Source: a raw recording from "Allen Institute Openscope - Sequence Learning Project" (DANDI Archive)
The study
Head-fixed mice on a running wheel passively watch three 2 s greyscale natural movie clips (A, B, C) while two-photon imaging covers four visual cortical areas at two depths each. Random-order sessions come before and after training on the fixed sequence A-B-C. The collection was made to ask whether cortical neurons come to predict a learned sequence, and whether this is common to several areas.

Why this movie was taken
It is one recording of many, not chosen for what it shows. Awake male mouse 695164 (144 days, Cux2-CreERT2;Camk2a-tTA;Ai93), after three training sessions, 15 min into a random-order session; anteromedial visual cortex (AM), 231 µm deep. GCaMP6f in upper-layer excitatory neurons brightens when a cell fires. Left: fluorescence. Right: dF/F against each pixel's median in this clip, 0% black to +27% white; flickering speckle is noise. 142 frames, 0-59.32 s, about 0.42 s apart, each averaging 4 raw frames; pixels 1.2 µm; motion-corrected, cropped, smoothed. Onsets (s): A 4.8, 12.8, 16.8, 22.8, 26.8, 30.8, 54.8, 56.8; B -1.2, 18.8, 20.8, 32.8, 58.8; C 0.8, 6.8, 24.8, 28.8, 34.8, 38.8, 40.8, 52.8; grey 2.8, 8.8, 10.8, 14.8, 36.8, 42.8-50.8 (every 2 s). Mean running speed per 3 s varies from 3 to 34 cm/s.

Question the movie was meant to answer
Does fluorescence in this field change over the minute, where and when, and does any change relate to the clips, grey screen or running?

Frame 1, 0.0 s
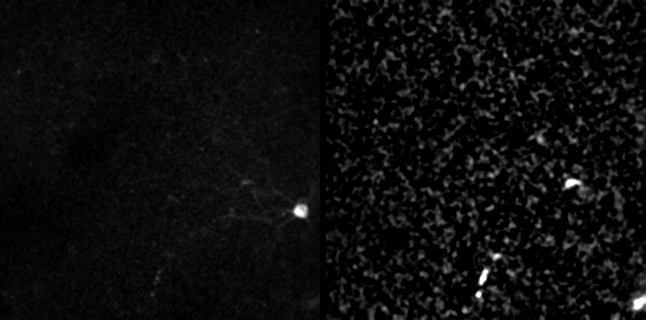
This is layer 2/3 of anteromedial visual cortex, a higher visual area where pyramidal neurons combine visual input with signals about locomotion and arousal. When such a neuron spikes, calcium enters through voltage-gated channels and GCaMP6f brightens, then fades over hundreds of milliseconds. Calcium in a thin process may reflect back-propagating spikes or local dendritic input, or, in an axon, passing spikes. Because the clips come in random order after training, a response could reflect the image, running or learned expectation, and one minute offers few repeats to separate them.

The mouse is now about 1.2 s into clip B. Most of the field is dim, probably because GCaMP-filled excitatory cells here are few, quiet or weakly expressing. One soma with dendrites fanning out to one side dominates the raw fluorescence, yet it stands out little in dF/F, so it is near its own median; brightness alone does not show that it is firing. Calcium signal is raised instead in a short segment beside its upper dendrites, in a beaded process farther away, perhaps axon or spiny dendrite, and in a structure at the field's edge, possibly a cut-off soma. Whether clip B drives them cannot be judged from one frame.

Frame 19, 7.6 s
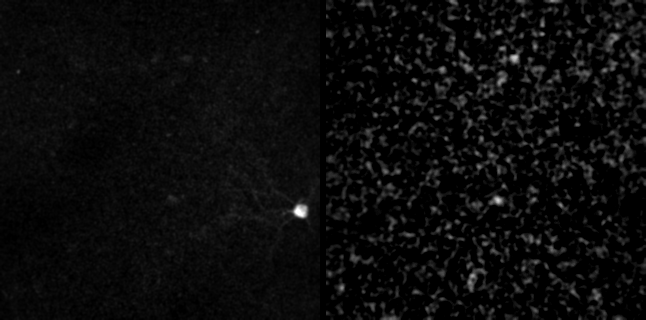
The calcium in the structures active at the start cleared within about 1.3 s. The segment beside the upper dendrites and the beaded process were already falling at 0.4 s, while clip B still played, and were in the noise by 0.8 s; the edge structure followed by 1.3 s. None recovered through clip C, grey, clip A and the start of another C. That speed fits GCaMP6f fading after brief spiking or local input, as pumps and buffers clear calcium. Because the fall began before B ended, the switch to C did not cause it. A transient B response or spontaneous activity remain possible; B has not yet repeated.

Other small sites flickered weakly in turn, including one at the field's upper edge in grey (2.9-4.2 s) and one below the large neuron at 5.5 s. The whole field also brightened by about 1% at 5.0-5.5 s, just after A replaced grey. Neuropil calcium could do this, but one event cannot exclude movement or screen light.

The bright neuron never rises, suggesting strong expression or high resting calcium rather than a response to any clip. Now, 0.8 s into C, two small spots are slightly raised over faint blobs. They were not raised 0.5 s into the previous C, so they are not yet evidence of a clip response.

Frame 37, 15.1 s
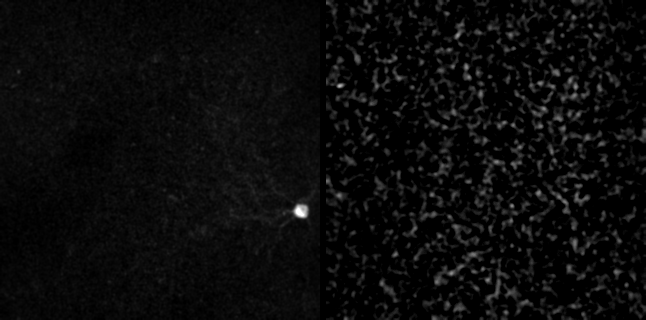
Several cells fired in brief, staggered bursts that began in clip C and peaked during grey. One of the two spots slightly raised at 7.6 s became strong at 8.0 s, 1.2 s into C, faded by 8.4 s, and surged again at 10.1-10.5 s in grey. Its soma-sized neighbour rose at 9.7 s, was up alongside it at 10.5 s, and stayed strong from 11.4 to 12.6 s. Both are visible at once and each also rises alone, so they are probably two separate cells; a shared focus shift would not explain it.

The segment by the upper dendrites and a beaded process also surged together at 10.5-11.8 s, the segment being faintly raised from 10.1 s. They occupy the sites active at the start, so their repeated co-activation hints at one neuron's neurites or a common input. Another small body was up at 12.2-12.6 s.

All were quiet by 13.5 s, during clip A, and remain so now. Firing without a clip weakens the clip B reading and favours spontaneous or state-related drive, though responses to clip offset or expectation remain possible. The bright neuron stays steady.

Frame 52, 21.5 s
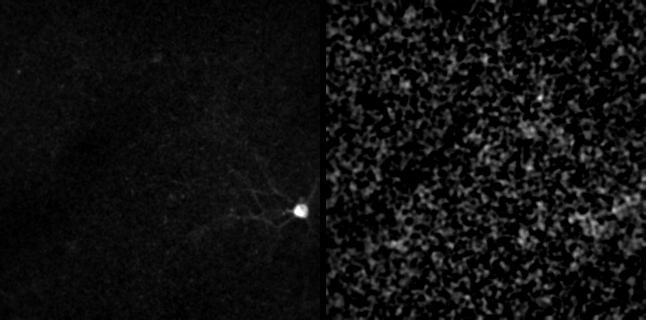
Clip B does not reliably drive the structures active at the start: through its whole first repeat, from 18.8 to 20.6 s, the segment by the upper dendrites and the beaded process stay within noise. The opening burst therefore looks more spontaneous or state-related, though one repeat cannot exclude a sparse, unreliable response.

The edge structure from the opening, a roughly soma-sized body in the field's corner, becomes active again, this time without the other two. It is raised at 15.6-16.4 s in grey and gone by 17.2 s, consistent with brief spiking in one neuron not tied to the pair. Only weak flickers follow through A and the first B.

At 21.5 s, 0.7 s into the second B, fluorescence rises by about 1% across the field. The large neuron gains more, about 7% at its soma, and its upper and lower dendrites both brighten. That could be neuropil calcium plus weak activity in this neuron. It falls in the 3 s when mean running speed recovers from 3 to 21 cm/s, so arousal or a small depth movement is also plausible, and it cannot yet be called a clip response.

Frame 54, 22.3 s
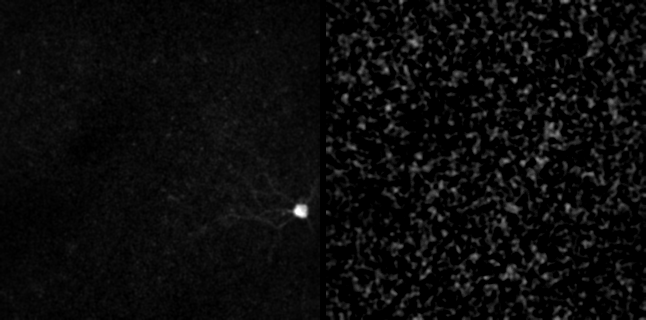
The diffuse rise lasted two frames and then ended: it was still about 1% across the field at 21.9 s, with the large neuron's soma still about 7% up, and had gone by 22.3 s while clip B was still playing. The lower dendrites dimmed over these frames while the upper ones stayed relatively bright. Unrelated tissue and the large neuron fell together, as brief shared neuropil activity clearing, a passing arousal change or a small depth movement would produce. GCaMP6f can decay this fast, so the frames do not decide between them.

The clip B comparison is more informative. At 21.9 and 22.3 s, about 1.1 and 1.5 s into B, the segment by the upper dendrites and the beaded process do not rise clearly above noise, although they were active at a similar point in the first B. Two repeats have now failed to reproduce that burst, further favouring spontaneous or state-related activity.

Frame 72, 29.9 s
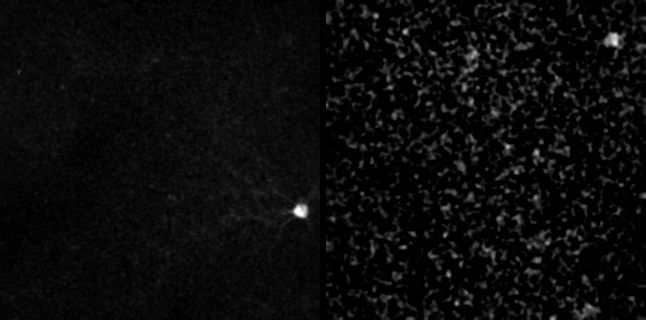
Three separate cells fired sparsely, one after another, and this time during clips. A small compact body rose at 23.1 s, 0.3 s into A, stayed up through the rest of A and into C, and was gone by 26.1 s; a second site nearer the large neuron flickered with it at 23.1-24.4 s. A round, soma-sized body on the opposite side of the field then rose at 26.9 s, as the next A began, peaked at 27.3 s and had cleared by 28.2 s. Now, 1.1 s into C, a third body near the first but clearly separate is raised. The three bodies each also appear faintly in raw fluorescence while their neighbours stay dark, which fits spiking in weakly labelled neurons better than a brain shift.

None of them repeats with its clip: the first is quiet in the second A, the second was not up in the first A, and the third was flat in the previous C. The second body's rise almost with A's onset is also early for a visual response. Spontaneous or unreliable responses remain likely. The earlier suggestion that activity favours grey screen is weakened.

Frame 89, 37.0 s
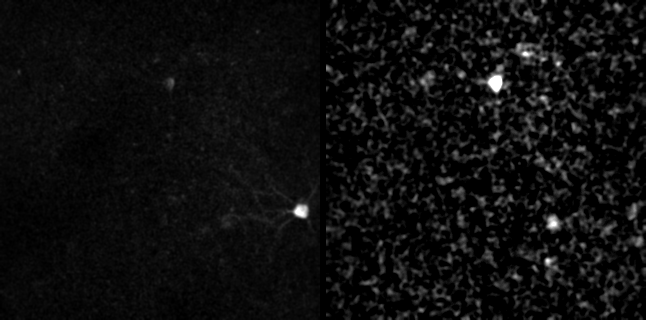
Several cells are now active nearly together, the strongest shared burst so far, and it began in the last moments of clip C. A soma-sized body was already near the top of the dF/F range at 36.6 s, just before grey was due at 36.8 s, with a small process below the large neuron raised beside it. It now passes that range and shows in raw fluorescence, while a second body brightens beside the large neuron's lower dendrites and a site near the upper soma rises. The upper soma and that site were also active at 34.1-34.5 s, late in B; the soma peaked at 34.9 s as C began and was back in the noise by 35.8 s, so they may share input. The large neuron's dendrites are clearer too, so a small depth shift could contribute to the weaker signals.

A response to grey therefore does not explain the start. Late-C input, spontaneous activity and arousal all remain possible; mean running speed over these 3 s is modest, 11 cm/s.

Before this, single cells again fired in turn. The body active at 29.9 s was quiet by 30.7 s; another near the field's edge was up at 31.1-32.8 s, during A; and a third on the opposite side peaked at 32.0 s, fading by 32.8 s.

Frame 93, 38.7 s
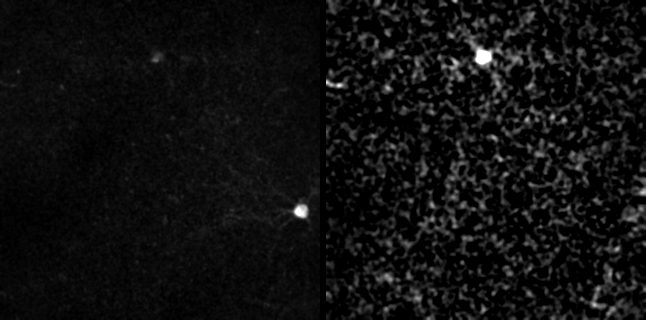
The shared burst is fading as calcium clears from each structure at its own pace. The body beside the large neuron's lower dendrites is weak at 37.9 s and gone by 38.3 s. The strongest soma dims in raw fluorescence from 37.4 s but stays raised until 38.3 s, as expected after a larger calcium load or a few late spikes. One small site resolves into a beaded neurite at 37.4 s, then fades by 38.3 s, so its calcium peaked slightly later than the soma's.

At 38.7 s that soma has almost returned to baseline and a nearby, separate body surges. It occupies the place of the soma-sized neighbour that fired repeatedly in grey at 9.7-12.6 s, so it is probably the same cell firing again; the large neuron's soma has not moved enough to explain it. Faint process fragments also appear at the field's edge, so a depth shift could contribute to the weaker signals.

The surge appears around the end of grey. C is due 0.1 s after this frame's time and each frame averages about 0.4 s, so it may have started just before or just after the clip. Spontaneous firing or arousal fits as well as a fast visual response; one event cannot show expectation.

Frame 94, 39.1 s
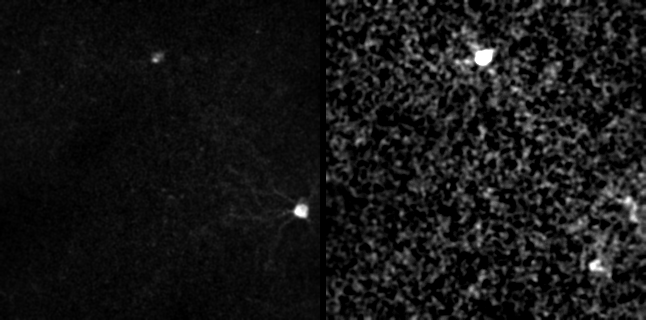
The whole field brightens, the largest shared rise of the movie so far: fluorescence is about 2.5% up everywhere, 0.3 s after clip C replaced grey. The large neuron's soma rises too, by about 11%, and its dendrites with it. Shared neuropil activity at the return of a clip, an arousal change, or both, would do this. In mouse V1, neuropil responses to visual stimuli are coherent over hundreds of micrometres and more reliable than those of single somata (PMC5519560). The brightening is larger in bright tissue than in dark vessel-like areas, as tissue fluorescence would be and evenly added screen light would not.

The upper soma is probably still spiking: it stays past the top of the dF/F range and its raw brightness nearly doubles its rise of 38.7 s, so C's early visual input may be adding to activity that began around the switch. A patch also appears below the large neuron, but about 70 µm from the body active at 37.0 s, so it is a different site.

The large soma has shifted sideways by a fraction of a micrometre, which can explain the stronger dF/F along one side of it. Some movement is therefore present, but it does not obviously account for a rise across the whole field.

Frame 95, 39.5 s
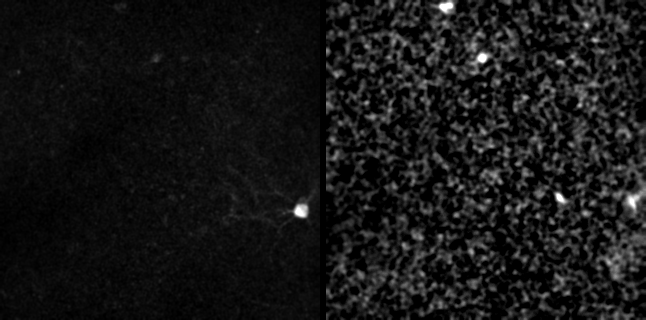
The field-wide rise holds at its maximum, about 2.7%, 0.7 s into clip C, while single-cell activity moves on. The upper soma has dimmed sharply in raw fluorescence, from more than double its usual brightness to about a third above it, so its firing has probably slowed or stopped while C continues. A body at the field's upper edge has risen from noise and appears faintly in raw fluorescence, probably another cell spiking. A short segment among the large neuron's dendrites also brightens; it lies about 25 µm from the one active at the start, so it is a different structure, and local dendritic input or a passing neurite could explain it.

Both rises follow C's onset at a plausible visual delay, and the shared brightening suggests the surrounding network is engaged too. One trial cannot separate a response to C from the ongoing staggered burst or arousal. The C at 40.8 s offers a comparison, although it will follow C rather than grey.

Movement remains a confound near the large neuron: its soma is still slightly displaced, and dF/F stays stronger along one side of it. The patch below it is gone within 0.4 s, as movement or fast calcium decay would allow.

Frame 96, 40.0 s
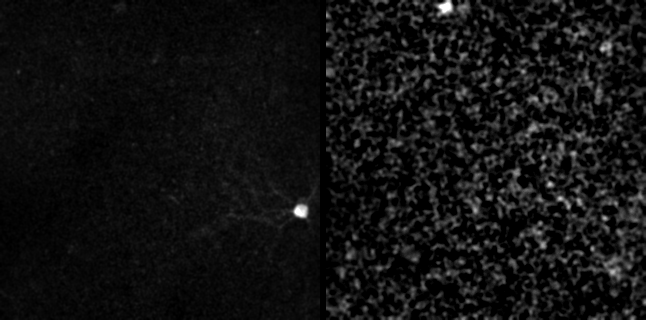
The shared activity is subsiding while clip C plays. The field-wide rise has fallen to about 1.6% and the large neuron's soma to about 6% above its median. The body at the field's upper edge is the only strong compact signal, holding its calcium for a second frame and still faintly visible in raw fluorescence. A few late spikes or a larger calcium load would explain why it outlasts the others. The upper soma has fallen back into the noise about 1.3 s after its surge, consistent with GCaMP6f decaying once firing stops, and it did so while clip C continued, so C does not sustain it.

The short segment among the large neuron's dendrites has dropped to about half, fitting brief local dendritic input or a passing neurite. The one-sided rise beside the large soma disappears as the soma returns to its usual place, supporting movement for that patch. The field-wide signal fades more gradually, as clearing calcium would. The edge body remains the best candidate for a C response to check after 40.8 s.

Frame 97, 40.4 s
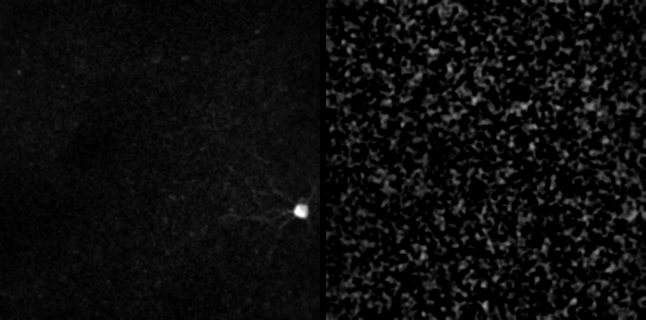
The burst is over: calcium in the body at the upper edge has fallen almost into the noise within one frame, and no other cell or neurite has risen. That body was raised at 39.5 and 40.0 s and lost its signal while clip C, now 1.6 s old, was still playing. Its firing therefore probably stopped just before or around 40.0 s, so any response to C was transient rather than sustained.

The field-wide brightening has ended as well, about 1.5 s after it began, also with C still on. A transient after the return of a clip would behave this way; light leaking from the screen would more likely last as long as the clip. The drop in the edge body is rapid for a signal that strong, though GCaMP6f could account for much of it after a few spikes.

The next C begins in about 0.4 s from a quiet baseline, making it a cleaner test of both the edge body and the shared rise, although C following C may also bring adaptation.

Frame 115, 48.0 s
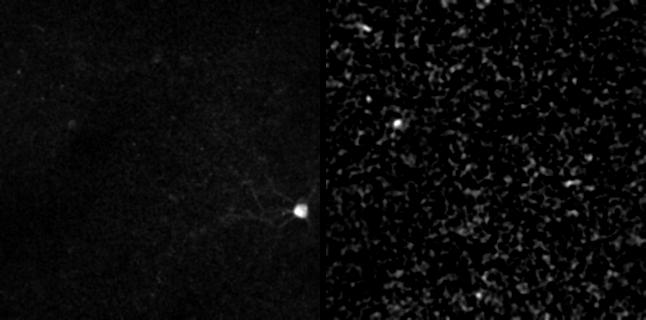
Two far-apart neurites became active together twice during prolonged grey, strengthening the idea that they belong to one neuron or share input. The short segment by the upper dendrites and the beaded process, the pair seen at 0 and 10.5-11.8 s, began rising at 42.9 s, just as grey began, peaked at 43.8-44.2 s, sank by 45.4 s and returned almost as strongly at 47.1-47.5 s. Only faint traces remain now. With no clip playing, spontaneous or state-related drive fits best; mean running speed was fast here, 23-31 cm/s.

Other structures fired in turn: a soma-sized body seen in A at 27.3 s rose again at 43.8-44.2 s, and a process below the large neuron was up at 45.4-46.3 s. A compact body on the opposite side, slightly raised from 46.3 s, is now strong and visible in raw fluorescence, probably a cell spiking.

The repeated C gave no support for a simple C response: the upper-edge body stayed in the noise throughout it, and there was no field-wide surge like the one after grey. A different small body near the two upper somata did rise at 41.6 s, 0.9 s into C, but once only. Adaptation after C, or a response to change from grey, could explain the contrast.

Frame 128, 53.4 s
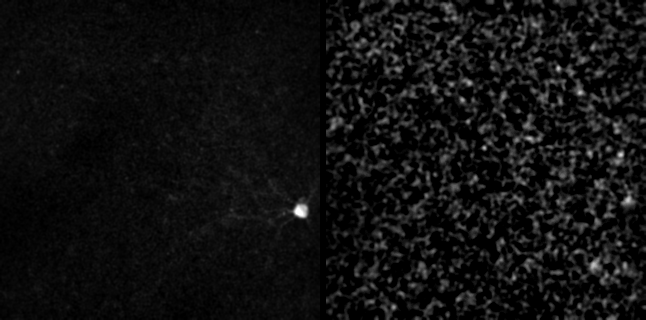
A second strong shared burst occurred deep in prolonged grey, so neither a clip nor its offset is needed to recruit these neurons together. The compact body active at 48.0 s was nearly back in the noise by 48.8 s, then returned at 49.2-49.6 s along with a chain of beads, a neurite below the field's centre and a body above the large soma. The beads lighting up in line suggest one axon or spiny dendrite carrying spikes or local input. By 50.5 s only one bead and faint traces remained; by 51.7 s the field was almost quiet. This comes nearly 7 s after the last clip and in the fastest running of the minute, about 34 cm/s, so spontaneous, arousal or running-related drive fits best, although the earlier burst at 36.6-37.4 s came with slow running.

Now, 0.6 s into C, fluorescence rises by about 1.3% across the field, with weak patches by the large soma and below it, at a site also raised at 39.1 s. This is the second time C has replaced grey and a shared rise has followed. That begins to look like a neuropil response to the return of a clip, though movement or arousal could still do it, and A has not been compared here.

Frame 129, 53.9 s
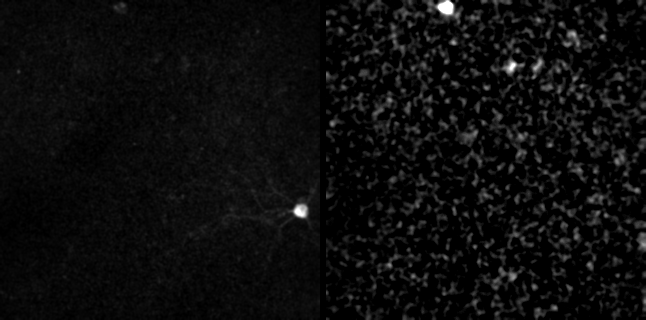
A cell at the field's upper edge now fires strongly, 1.1 s into C: its dF/F goes past the top of the range from noise within one frame, and its body appears in raw fluorescence. It lies at the same place as the edge body that rose 0.7 s into the C at 38.8 s, so it is very probably the same cell. It has now been active in both Cs that followed grey but in none of the other Cs, including the C that followed C, and it was not raised when A followed grey. An adapting or context-dependent visual response would look like this. Two matches amid frequent spontaneous firing remain suggestive only.

Two smaller sites below it also rise, the stronger one over a faint blob, so several neurons or neurites may share this input or an arousal change.

The field-wide rise at 53.4 s has almost gone while C plays on, so it was transient like the earlier one. The patches beside and below the large soma vanish with it. The large neuron's dendrites are no clearer than before, so a depth movement is not evident here; brief neuropil calcium explains the rise at least as well.

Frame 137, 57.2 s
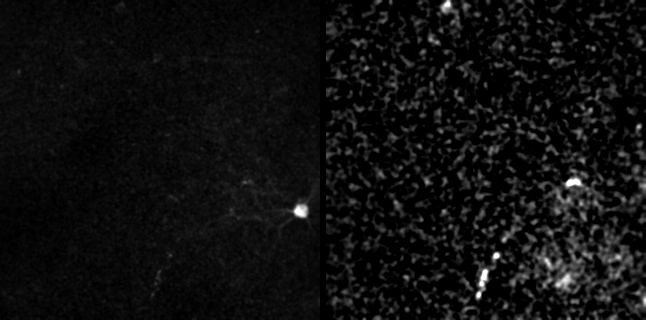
The two distant neurites have become active together again, now with both clearly visible in raw fluorescence. The short segment by the upper dendrites and the beaded process, the pair seen at 0, 10.5-11.8, 42.9-44.6 and 47 s, are quiet at 56.0 s, rise together at 56.4 s and strengthen through 57.2 s, when more beads light up in line. This supports one neuron's neurites or a shared input. The rise starts 0.4 s before this A begins, late in the previous A, so this A did not trigger it.

A diffuse dF/F rise below the large neuron appears at 57.2 s and is local rather than field-wide. A similar patch was seen there at 5.5 s, early in another A, but not in the other As. Neuropil or out-of-focus dendrites could contribute, but so could a depth shift; that neuron's soma stays steady.

The upper-edge cell stays strong to 54.7 s, then is weaker but intermittently raised through both As, so its activity is not confined to C. Across the field, the compact body active at 48.0 and 49.6 s begins rising late in C, peaks by 55.1-55.5 s and is quiet by 56.0 s, so A did not start it.

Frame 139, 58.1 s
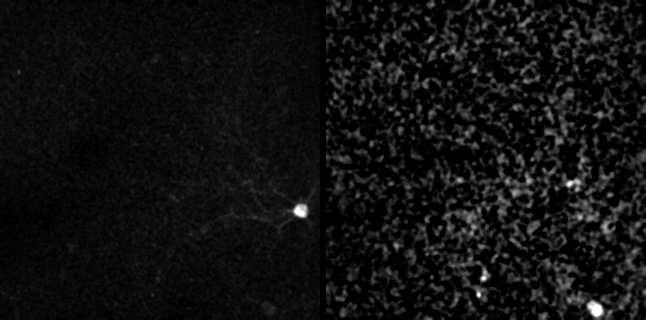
The two distant neurites are clearing their calcium together, which strengthens the case that one cell's spikes or a common input drives both. The short segment by the upper dendrites and the beaded process stay strong at 57.6 s, then both sink to roughly 60% of their peak by 58.1 s, 1.3 s into A. Matched onset and decay fit one brief burst that ended while A continued.

A compact body near the field's lower edge now surges from noise within one frame and appears in raw fluorescence, about 40% above its usual level, probably a cell spiking. One rise cannot make it an A response.

The upper-edge cell is quiet from 57.6 s. The diffuse rise below the large neuron had vanished by then, while the neurites were still strong, so it was not simply their spread signal. A weaker brightening, about 1.3% on average and strongest toward the large neuron's side, returns at 58.1 s; movement or brief neuropil activity remains possible for both.

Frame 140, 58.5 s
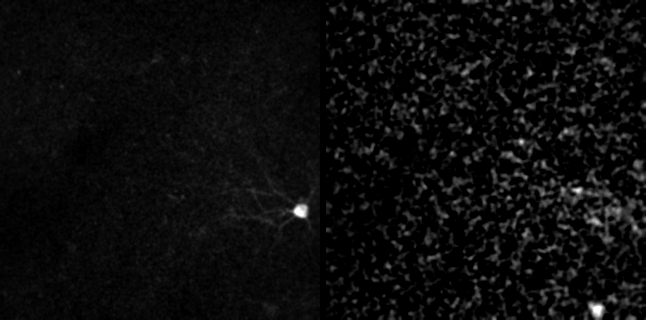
The two distant neurites have finished their burst, while the compact body near the lower edge keeps its calcium raised. The beaded process has sunk into the noise 1.7 s into A, as expected for GCaMP6f after a brief burst. What remains bright near the short segment has moved onto one of the large neuron's dendrites, so it is probably that dendrite brightening rather than the segment still being active.

The large neuron's branches stand out more than at any other time in the minute, the lower ones most, and dF/F rises in patches along them and beside its soma, which itself gains only about 5%. That uneven pattern, with no rise in the rest of the field, fits movement in depth better than whole-cell spiking, although local dendritic calcium could contribute.

The lower-edge body remains strong in dF/F and faintly visible in raw fluorescence, dimming in step with neither the dendrites nor the field, so spiking is the likelier cause. Its surge began during A, before B is due in about 0.3 s, so B did not start it; one event cannot tie it to A.

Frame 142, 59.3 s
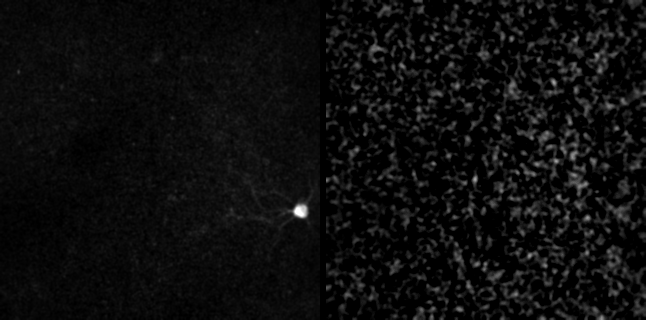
The field ends the minute quiet: the compact body near the lower edge drops to a weak remnant by 58.9 s and is in the noise by 59.3 s. Its calcium was already falling only about 0.1 s after B began, too early for the clip to have stopped its firing, and GCaMP6f can fade this fast after a few spikes. The patches along the large neuron's dendrites vanish in the same frame and its branches dim, so movement may have hastened the apparent loss.

No cell or neurite rises clearly 0.5 s into B, though a later response is not sampled.

Over the minute, small groups of neurons fired briefly, in grey and during clips, without reliably following A, B or C. The field as a whole behaved differently: it brightened slightly after all five changes from grey to a clip, A or C alike, most at 39.1-39.5 s. That fits a shared response to a clip's return more than one to a particular image. The compact events show no steady relation to mean running speed, though 3 s averages are coarse. So few repeats cannot exclude sparse visual or learned responses.

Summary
In layer 2/3 of AM, pyramidal neurons combine visual input with locomotion and arousal signals; spikes let calcium in, and GCaMP6f reports it briefly. Activity of single structures was sparse and staggered. A short segment and a distant beaded process were active at 0 s and quiet by 0.8 s; the same pair returned at 10.1-12.2, 42.9-44.6, 46.7-48.0 and 56.4-58.1 s. Single bodies fired in turn from 23.1, 26.9 and 29.9 s during clips, and others fired in grey. Shared bursts came at 36.6-37.9 s, beginning late in C, at 38.7-40.0 s, around the change from grey to C, and at 49.6 s, deep in prolonged grey. A cell at the upper edge rose at 39.5-40.0 s and surged at 53.9 s. Most signals faded within about 0.4-1.5 s of their peak, as expected once spiking stops. The field as a whole also brightened by 1-3% at times, most at 39.1-39.5 s. Small movements probably shaped some patches around the large neuron. The field was quiet at 59.3 s.

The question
Yes, fluorescence changes, on two scales. Small scattered structures light up for about a second (compare 0.0, 29.9, 39.5 and 53.9 s with 59.3 s). None reliably followed A, B or C: the opening burst did not recur in two later Bs, and the burst at 49.6 s needed no clip. Spontaneous or state-related firing fits best. The whole field, in contrast, brightened after all five changes from grey to a clip (4.8, 12.8, 16.8, 38.8, 52.8 s), on average by about 1% and most at 38.8 s, an effect unlikely by chance, but hardly changed when grey followed grey. Some clip-to-clip changes (18.8, 20.8, 54.8 s) had smaller-than-peak but similar rises. The same mouse's LM recording shows it at all four grey-to-clip changes. It followed both A and C, so it reports a clip's return more than its identity; in V1, neuropil is visually driven and coherent over at least 200 µm (PMC5519560). It grows with tissue brightness and fades while the clip plays, which argues against screen light alone; movement and arousal remain possible. Running, known only as 3 s means, shows no clear relation: compact events were as common in some slow stretches (5-11 cm/s) as in fast ones. Other work finds mixed, on average negative, running modulation in AM during stimuli (PMC8967903). Sparse visual or learned responses remain possible, because few repeats were seen and single spikes are often missed in this mouse line (PMC8060029).

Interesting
1. Two distant neurites rose and fell together in every episode, correlated at 0.94 over the minute, while no other site followed them. They could belong to one neuron or share input. Co-activity is convincing; common origin is uncertain. Trace them in a z-stack, correlate them over the whole session, and test whether stimulating one candidate soma recruits both.

2. The upper-edge site occupies the same place at 39.5 and 53.9 s, supporting one cell. It rose in both Cs that followed grey, in none of the other six Cs, and in none of the three As that followed grey. This could be adaptation or context dependence. Confidence is low, because it stayed intermittently active into later As. Compare many grey-to-C, C-to-C, grey-to-A and grey-to-B transitions, with running matched.

3. The large neuron is very bright, yet its soma never shows a strong transient. It gained only about 7% at 21.5-21.9 s and up to 11% at 39.1-39.5 s, when the whole field rose. Strong expression, high resting calcium or indicator saturation could explain this; a median baseline would hide constant elevation, and weak firing or slight movement could give the small rises. Check nuclear filling, detector saturation and responses across the session, or record its spikes by targeted patching.

